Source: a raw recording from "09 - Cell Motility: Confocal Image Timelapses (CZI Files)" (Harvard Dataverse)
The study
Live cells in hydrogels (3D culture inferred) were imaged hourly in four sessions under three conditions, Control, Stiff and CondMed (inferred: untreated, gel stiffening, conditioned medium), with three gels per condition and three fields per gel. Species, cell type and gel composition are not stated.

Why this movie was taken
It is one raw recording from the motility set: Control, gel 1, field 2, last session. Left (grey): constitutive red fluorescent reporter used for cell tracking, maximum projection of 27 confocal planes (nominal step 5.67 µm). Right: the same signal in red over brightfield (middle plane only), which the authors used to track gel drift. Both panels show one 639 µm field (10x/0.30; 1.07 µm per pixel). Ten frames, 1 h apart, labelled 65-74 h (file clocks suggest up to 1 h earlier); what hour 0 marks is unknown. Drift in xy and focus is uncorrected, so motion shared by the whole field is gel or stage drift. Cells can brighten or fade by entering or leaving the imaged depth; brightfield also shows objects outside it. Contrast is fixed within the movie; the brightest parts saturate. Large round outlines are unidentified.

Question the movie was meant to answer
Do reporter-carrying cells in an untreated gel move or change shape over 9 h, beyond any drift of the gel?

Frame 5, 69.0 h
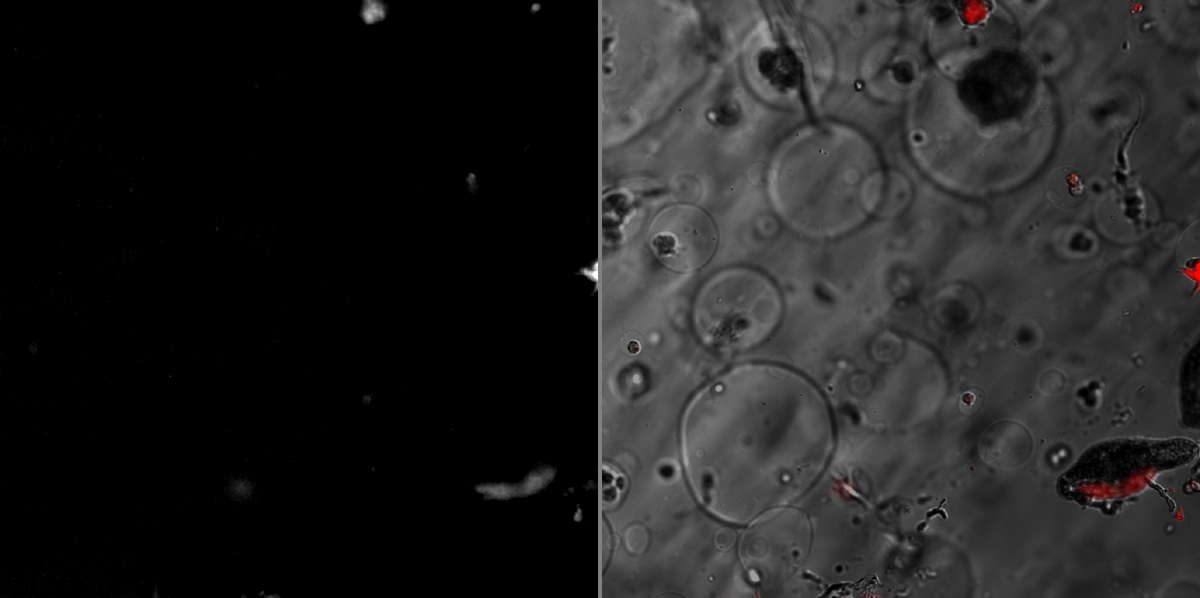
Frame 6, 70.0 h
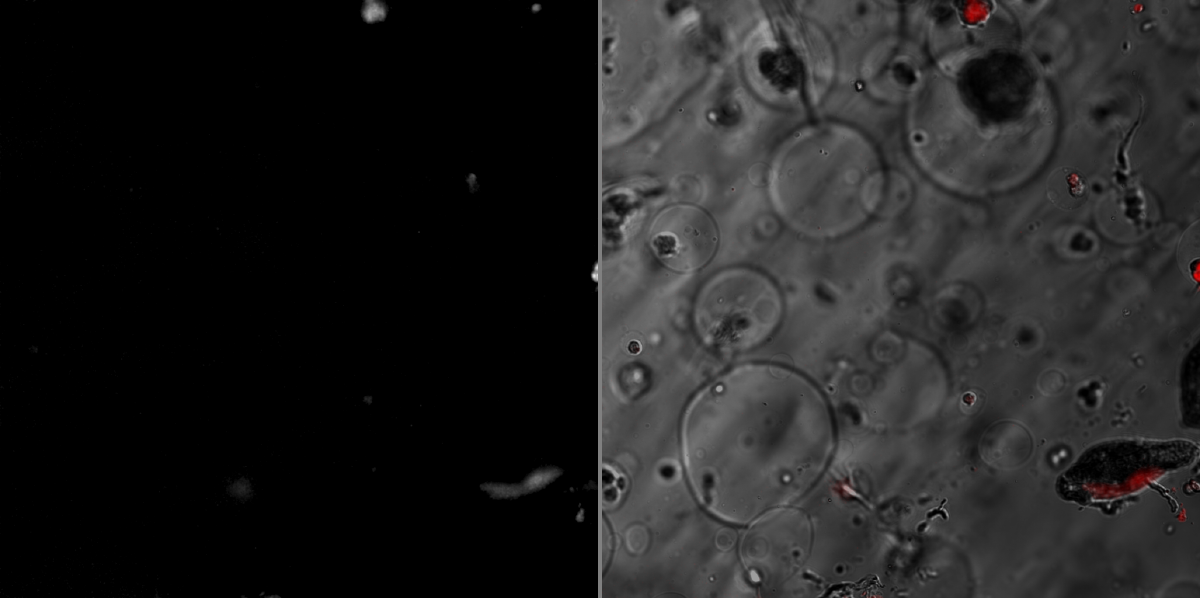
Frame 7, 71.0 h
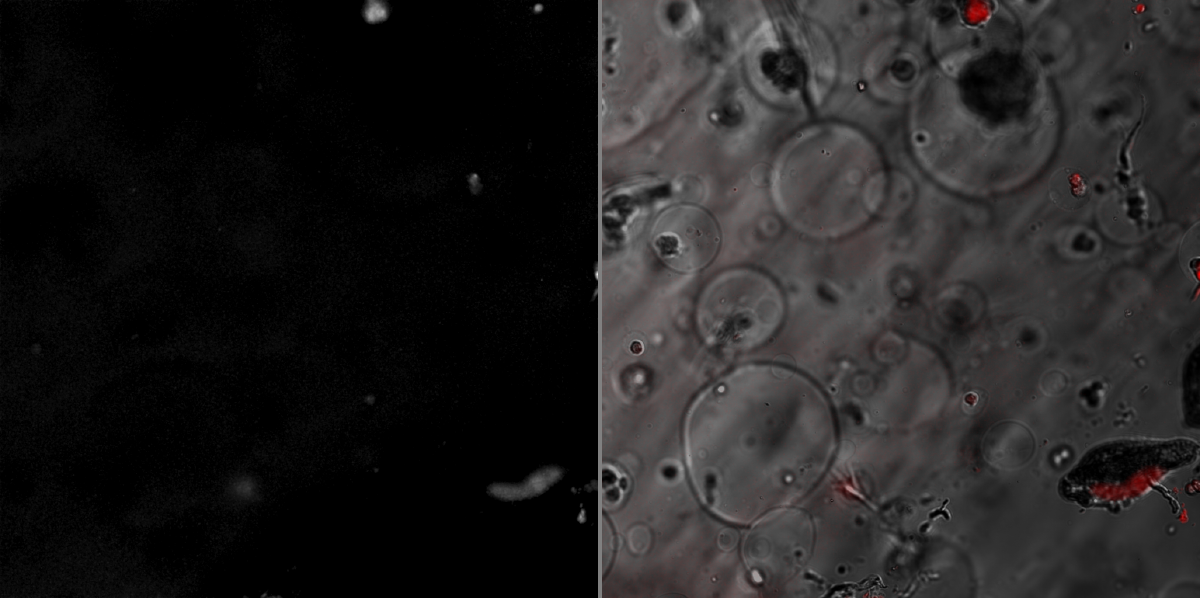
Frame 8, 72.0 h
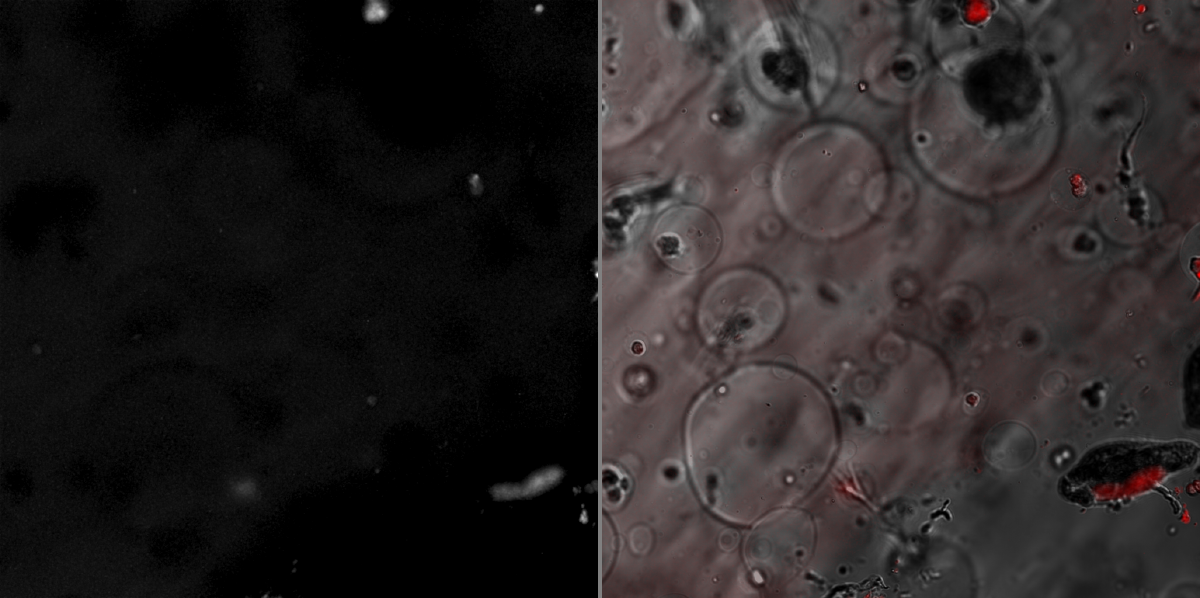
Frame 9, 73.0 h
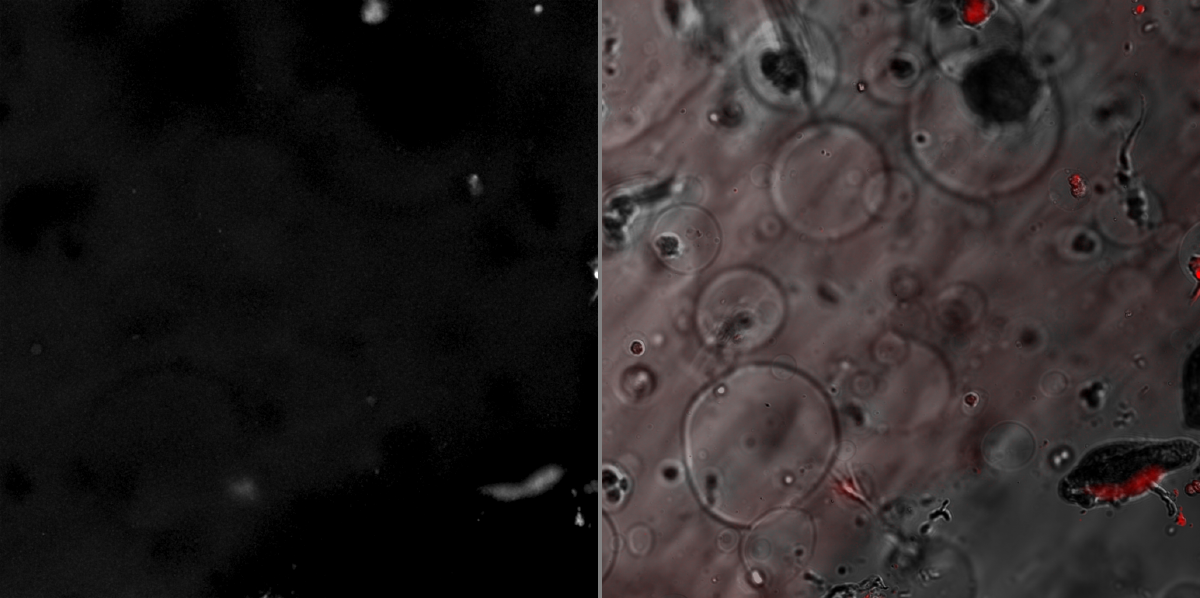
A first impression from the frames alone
A cell or clump without detectable reporter thickens an arm within an hour, then curves it past a round boundary. Seen: the arm is thin at 69-70 h, and its dark area roughly doubles at 71 h. At 72-74 h a curved tip grows on in the same direction, ending about 30-35 µm past where the arm ended at 71 h, while nearby outlines and inclusions move little. Inference: this is sustained, directed outgrowth steered by the boundary, and the most persistent extension in the movie. It is invisible to the reporter, so reporter-only tracking would score this region as inactive. Caveat: 71 h also brings the haze and general brightening, so part of the thickening may be an arm rotating into the single brightfield plane.

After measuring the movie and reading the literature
A dark cell arm thickens, then bends outward
In one gel field, one dark clump with no visible red signal darkened its short side arm within an hour and then showed a thin tip reaching further over three hours, which probably is ordinary cell behaviour, though an arm tilting into view is not excluded and steering by the nearby round outline is unproven.

The count is one arm in one movie. The test that would settle its meaning, a brightfield z-stack, cannot be run here, because only the middle plane is given.

What is seen: a dark granular clump at the left edge of an untreated gel carries a short side arm. After drift is removed, windows near it stay within one pixel. The arm's dark area rises from 191 to 438 µm² between 70 and 71 h, 2.1-2.3 fold at all three thresholds. From 72 h a thin tip appears and points along it darken in order, about 9 µm per hour. The arm's end gains 22-36 µm over 71-74 h, depending on threshold, mostly in the last hour. The first reader's observation stands.

What went against it: the arm was already there at 65 h, paled and returned by 69 h, and its tip began as a pale blur. That suggests motion through depth. Neighbours changed a little too: the small outline's free half fell to 0.913 correlation at 74 h, and droplet contrast rose 9% at 71 h, against 57% for the arm. An automatic search for advancing dark fronts found the arm, but also one other site here and 2-20 sites in each other movie, most where focus visibly changes. Darkening in order therefore does not prove growth.

My reading, inferred: a living cell or cluster extends a protrusion (about 65%). A constant-length arm tilting into the plane remains at about 30%, and the single-plane image could have produced the apparent thickening and lengthening. Drift, smoothing and the red projection could not have produced most of it, since neighbours change far less and it was measured in brightfield.

Steering by the outline is not supported. The path runs near its tangent at closest approach and then leaves straight, without wrapping it; the depths are unknown and there is one case. Absence of reporter cannot be decided, since the red channel is clipped and the clump blocks haze.

Other movies: 0 of 5 showed the same combination by eye; 2 of 5 showed an arm tip appearing or an arm shortening. The record says nothing of it and no companion paper was found. The nearest paper opened, PMC3857815, shows fibroblasts and fibrosarcoma cells extending protrusions in PEG gels; PMC6946139 shows faster sprout protrusions. Left as new is one unlabelled example without a tested mechanism. The raw red stack without clipping would test the reporter; new brightfield stacks would decide growth against tilt.

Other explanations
1. An existing curved arm of constant length tilts or swings into the brightfield plane: about 30%. For: fading and return at 65-69 h, pale blurred tip, abrupt darkening, fronts also found where focus changes. Against: the tip advances in order over three frames, but a tilt can do this too. Not excluded.

2. Whole-field drift, focus change or haze: about 2%. Against: neighbours change far less. For a small share: droplet contrast rises 9% at 71 h and neighbours' correlation drops at 74 h.

3. Debris or gel strands moving, perhaps pulled by a hidden cell: about 3%. Identity is unproven, but the outline beside the arm does not move.

Steering by the outline (a separate claim, about 10%): n = 1, and depths of arm and outline are unknown. For: at closest approach the hand-drawn path runs within 12 degrees of the outline's tangent, 21 px from its fitted centre (inner fitted radius 16 px). Against: it then leaves straight at 38-60 degrees to the tangent and does not wrap the outline.

Reporter-negative: cannot be decided. The red median is 0 in frames 1-7 after clipping, and at 71-74 h the clump is a shadow in the red haze, so it may mask dim reporter.

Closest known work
Nearest: PMC3857815 (opened at matching passages). Human dermal fibroblasts and HT-1080 cells in degradable PEG gels, 10-15 min intervals, drift subtracted with a non-cellular feature, tracked in minimum-intensity projections. It shows front extension, attachment, body contraction, rear release and split protrusions. Same: protrusions extending in a gel. Differs: known cells, z-stacks; the passages read mention no round outlines.

PMC6946139 (opened at matching passages): endothelial sprouts extending and retracting protrusions within minutes to seconds in 3D. Differs: fluorescent volumes, other cells.

PMC9036035 and PMC6342997: listed only, not opened. Searches for guidance around spheres or microgels returned nothing matching. What is left as new: only one unlabelled example beside an outline, with no tested mechanism.

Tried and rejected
Whole-field drift and defocus as main cause: rejected. Red-channel shadow as independent evidence of growth: rejected, because a static clump's red level changed too and the channel is clipped. Heat maps to rank this arm as unique: rejected; this field has spots at 0.17-0.37 (arm 0.19-0.20) and other movies peak up to 0.28, so 'most persistent extension in the movie' stays unproven. Automatic front test with reversed-time control: found the arm, but also 2-20 places in each other movie and, in reverse, 1 here and 2-18 elsewhere; not specific enough to prove outgrowth. A CondMed region showed mainly loss of focus and was not counted.

